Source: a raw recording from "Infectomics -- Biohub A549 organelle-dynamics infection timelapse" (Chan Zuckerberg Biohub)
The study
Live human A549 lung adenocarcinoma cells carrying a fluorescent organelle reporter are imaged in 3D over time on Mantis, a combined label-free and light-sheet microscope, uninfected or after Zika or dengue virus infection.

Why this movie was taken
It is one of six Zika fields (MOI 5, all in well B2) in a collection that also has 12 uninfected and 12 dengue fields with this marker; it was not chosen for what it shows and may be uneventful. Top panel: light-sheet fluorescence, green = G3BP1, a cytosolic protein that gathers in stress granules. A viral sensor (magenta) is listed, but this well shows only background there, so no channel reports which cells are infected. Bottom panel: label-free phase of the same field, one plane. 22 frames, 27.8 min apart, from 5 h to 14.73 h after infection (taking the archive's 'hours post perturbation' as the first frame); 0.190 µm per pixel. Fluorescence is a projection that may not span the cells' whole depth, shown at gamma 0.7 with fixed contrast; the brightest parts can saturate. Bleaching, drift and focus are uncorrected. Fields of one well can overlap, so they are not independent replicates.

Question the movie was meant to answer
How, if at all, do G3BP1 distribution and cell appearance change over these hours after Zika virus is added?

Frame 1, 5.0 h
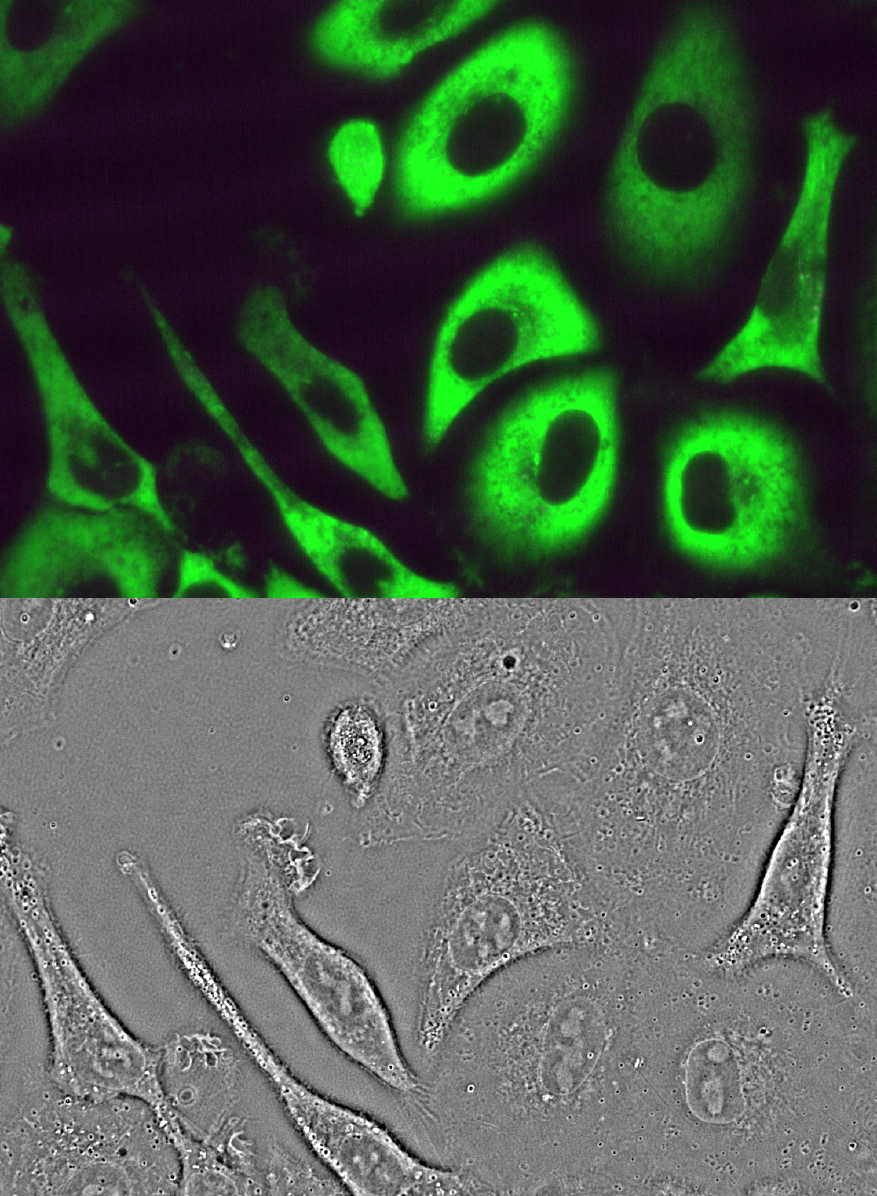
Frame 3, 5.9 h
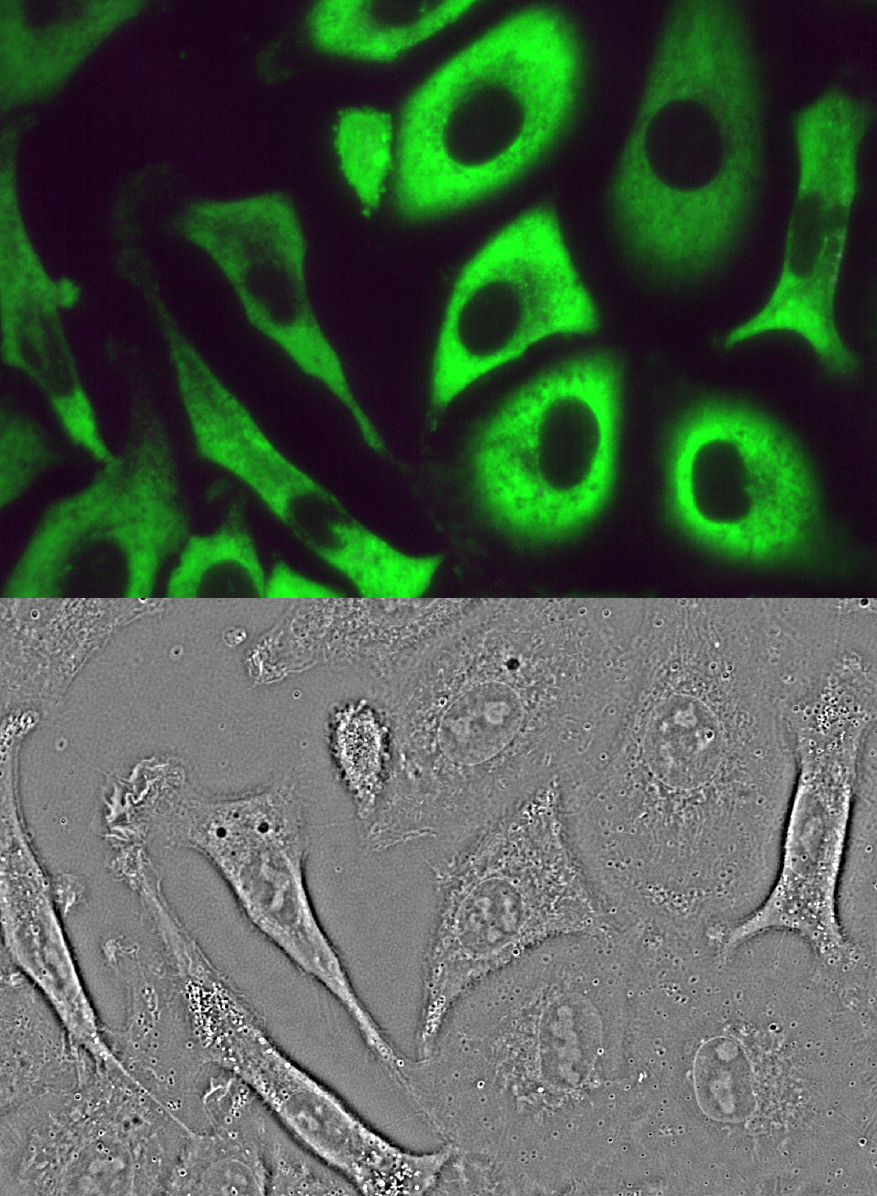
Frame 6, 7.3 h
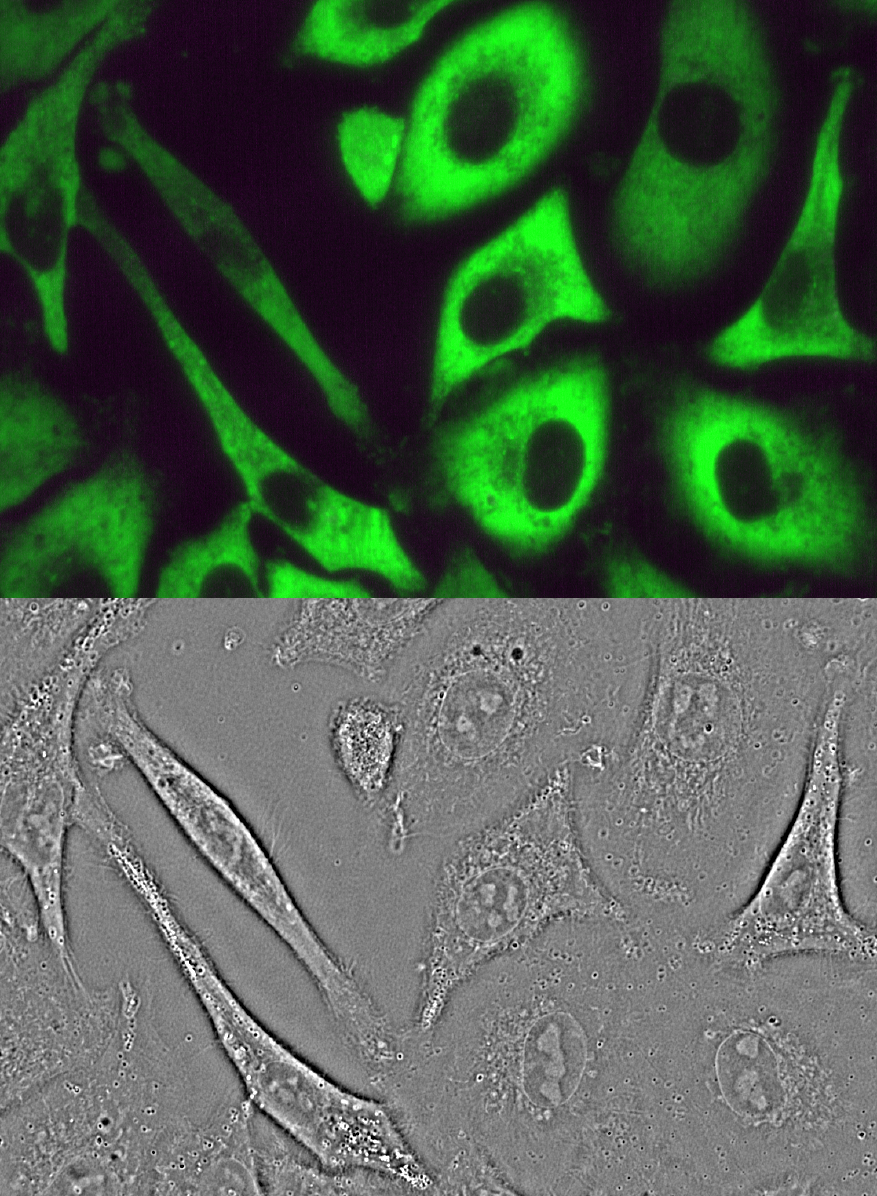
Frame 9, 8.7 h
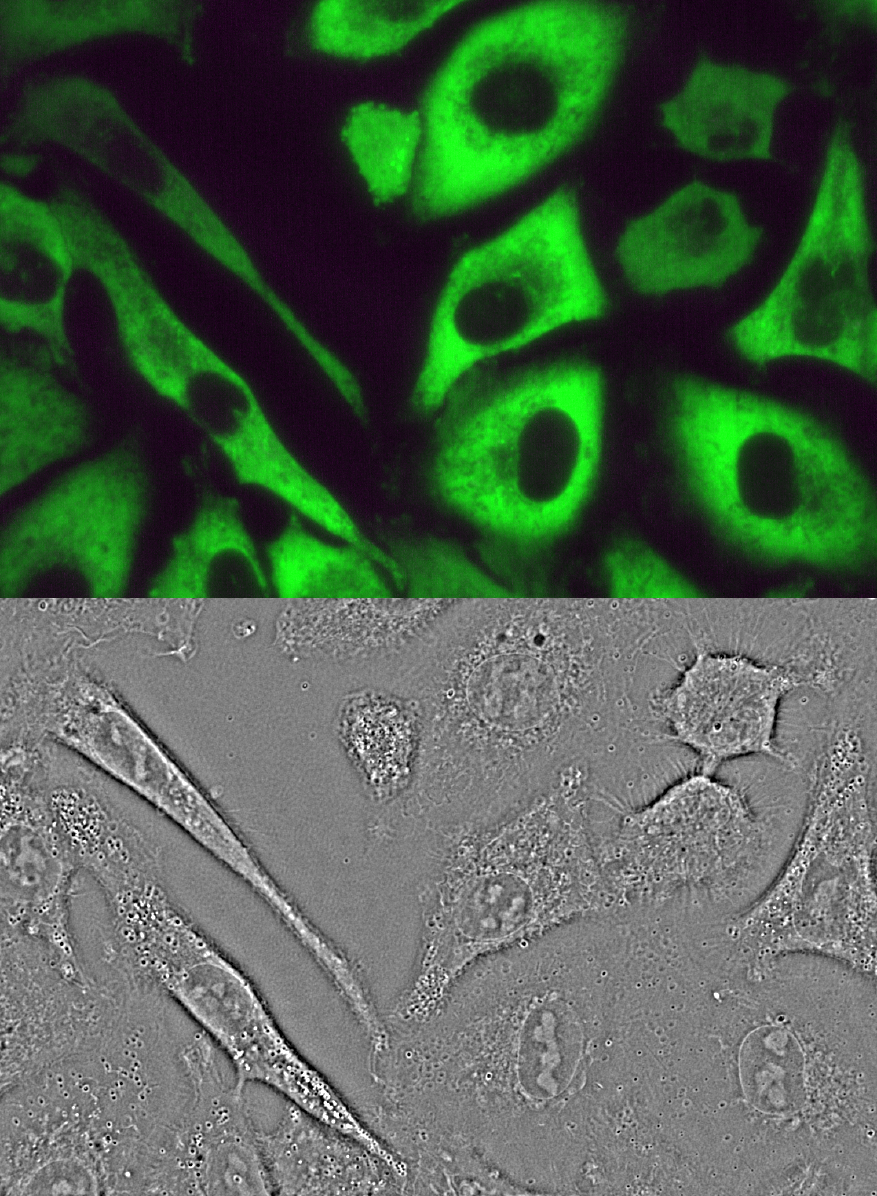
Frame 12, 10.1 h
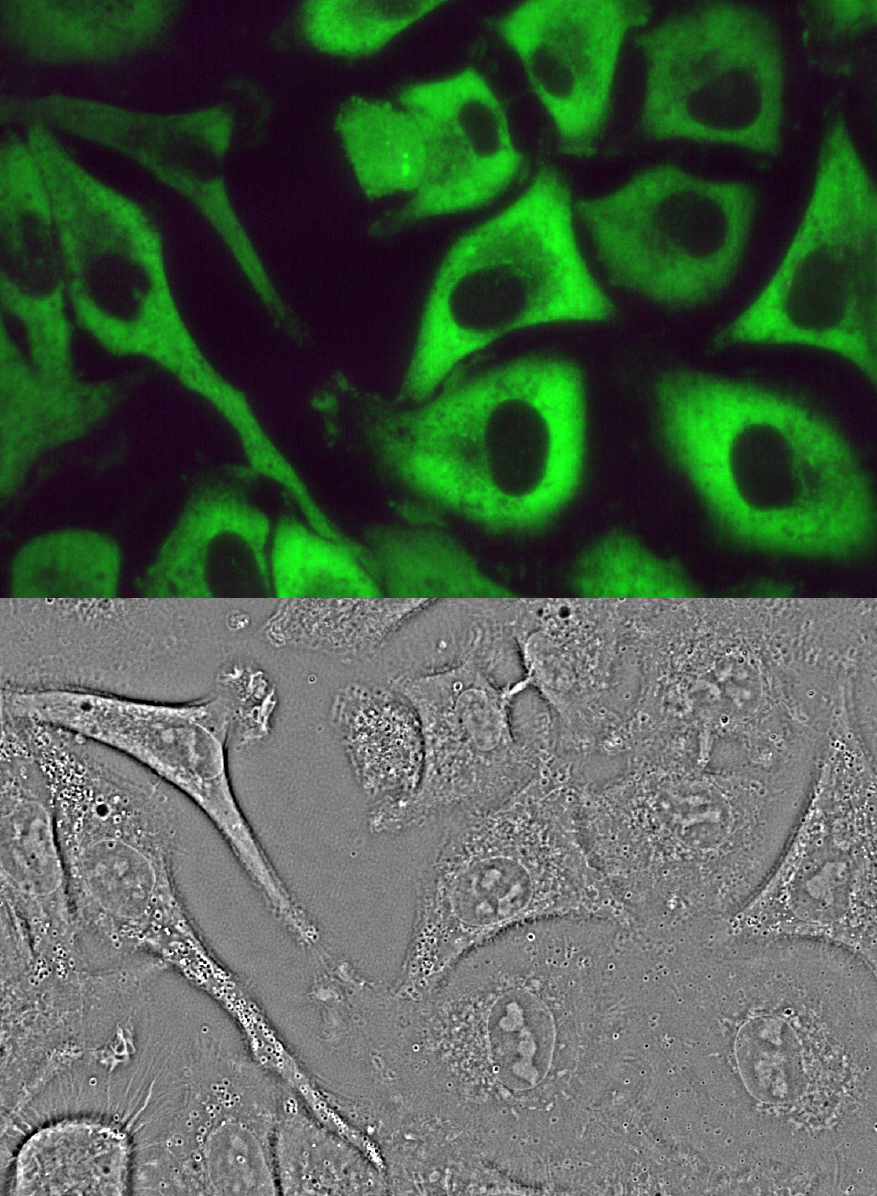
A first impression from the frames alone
A cell with no visible nucleus stays active for nearly ten hours beside a neighbour of matching reporter brightness. Frames: no G3BP1-free nucleus is seen in the compact cell at any time. It still spreads, repeatedly grows and withdraws marginal spikes, and keeps its cytosolic G3BP1. It stays beside the broad cell through that cell's rounding and division (9.6-10.1 h), then lies tightly against one daughter. Both cells are among the brightest in a field where brightness varies widely. Knowledge: anucleate cytoplasts can ruffle and spread for hours. Inference: it may be a cytoplasmic fragment shed by the broad cell or by its sister, which would explain the shared expression level and the lasting contact. The alternatives are a thick stressed cell whose nucleus is hidden in the projection, or brightness that matches by chance or saturation.

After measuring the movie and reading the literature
Small cell body without visible nucleus stays active
One small cell body with no nucleus visible in any of 22 frames kept changing its edge and spread over nearly ten hours, and held a few bright G3BP1 dots in the last twelve frames.

Three tests that this finding needs could not be run: a look through the z-stack or a DNA stain for a hidden nucleus, earlier frames for the body's origin, and a second marker for its bright dots. What follows concerns one body.

A small compact body lies beside a broad bright A549 cell. In most other cells G3BP1 leaves the nucleus as a dark hole. A hole test found none in the body in 22 of 22 frames, while outlining 5-10 regions per frame elsewhere. The test has faults: it misses nuclei in several narrow, dim or edge cells, and in frames 10 and 16 it outlines a gap. Enlarged phase frames show granules and no nuclear outline, although neighbours show theirs. The granules might mask one. The fluorescence projection may not span the cell's depth, so a nucleus outside it could produce this result. Saturation cannot, because the body is nearly unsaturated later.

The body looks alive. Its knobbly edge changes and its area grows from 123 um2 to about 215-240 um2 in well-outlined frames. It is not in mitosis: two mitotic cells still show shallow holes of 27 and 42 um2 and are round. A living fragment without a nucleus is the best reading, about 70%. A small dying cell or a hidden nucleus remain.

The suggested parentage is weak. Body and neighbour match within about 20% in frames 1-10, but other cells match too, and the body is dimmer than the adjacent daughter in 9 of 9 frames from 14 to 22. The two are apart in frame 1.

The first reader missed bright G3BP1 dots. A strict test finds at least one in 12 of 12 frames from 11 to 22, against 1 of 10 before, with peak contrast rising from 0.17 to 0.96. Such spots are not unique: 1-9 per frame are detected elsewhere, mostly weaker, two of them as strong. Whether they are stress granules is untested.

No other movie of five clearly repeats this. A knobbly body in another Zika field has holes of 4-12 um2 and shrinks; a dengue field has a dim inert one. None was noticed in sampled frames of two uninfected fields. Nothing links it to infection.

No paper comes with the record. The nearest paper opened, PMC7500557, used cytoplasts made on purpose, which keep their mechanics. What remains new is one apparently spontaneous case with lasting G3BP1 foci.

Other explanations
1) Dying or permeabilised small cell whose nucleus no longer excludes G3BP1 or has condensed (about 16%). For: coarse granules, knobbly edge, and a possible similar body in field_B_2_001001 rounds and shrinks. Against: this one spreads and keeps its reporter for 9.7 h; no condensed dark spot in 22 of 22 frames.
2) Intact cell with its nucleus hidden (about 12%). For: the projection may not span full depth and single-plane phase is granular; the hole test misses several narrow or dim cells. Against: none appears as the body spreads, and bright broad neighbours show nuclei in the same frames.
3) Cell held in mitosis (about 2%). The two mitotic cells tested still show 27 and 42 um2 of holes deeper than 0.2 (frames 8, 11), and they are round; the body has none and is spread.
4) Foci are aggregates, lysosomes or engulfed material (about 50% for the foci). For: few, long-lived, and early edge patches face the neighbour. Not tested.
5) Brightness match by chance: favoured over shared parentage.

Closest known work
Nearest opened: PMC7500557 (passages). REF52 and HT1080 cytoplasts made by mass enucleation keep their mechanical properties; it cites work that polarity and 1D/2D migration do not need the nucleus (Goldman 1973, Graham 2018, neither opened; an identifier recalled for Graham was not in the collection). Same: adherent mammalian cytoplasts stay functional. Differs: made on purpose, no G3BP1, not A549. Left as new: one apparently spontaneous case, and persistent G3BP1 foci in it.
PMC4552846 (abstract opening only): anucleate fragments cut from Dictyostelium bleb vigorously, and blebs form in leukocyte fragments. Differs: cut by needle, other cells.
PMC12341899 (opened passages): enucleated Amoeba proteus keep migrating. Differs: amoeba, microsurgery.
PMC6613768 (opened passages): Zika disrupts arsenite-induced stress granules, and G3BP1 lies with replication sites. Bears on the foci only.
PMC10830107 (abstract opening only): Zika RNA is prone to G3BP1-dependent condensation; a lead only.
Ten searches found no paper on G3BP1 foci in spontaneous anucleate fragments; one was specific.

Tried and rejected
Saturation as cause of a hidden nucleus: rejected; body saturation falls from 16-19% (frame 1) to 1-4% after frame 9 and still no hole. A loose puncta threshold flagged edge knobs and over 90 spots elsewhere; replaced by interior tests. Watershed outlines leaked into the daughter in several late frames, so those areas were dropped. One run returned no output and was redone. The body in field_B_2_001001 was first taken as a repeat; the hole test found holes in it, so it was downgraded. Parentage by brightness and any Zika effect were not accepted.

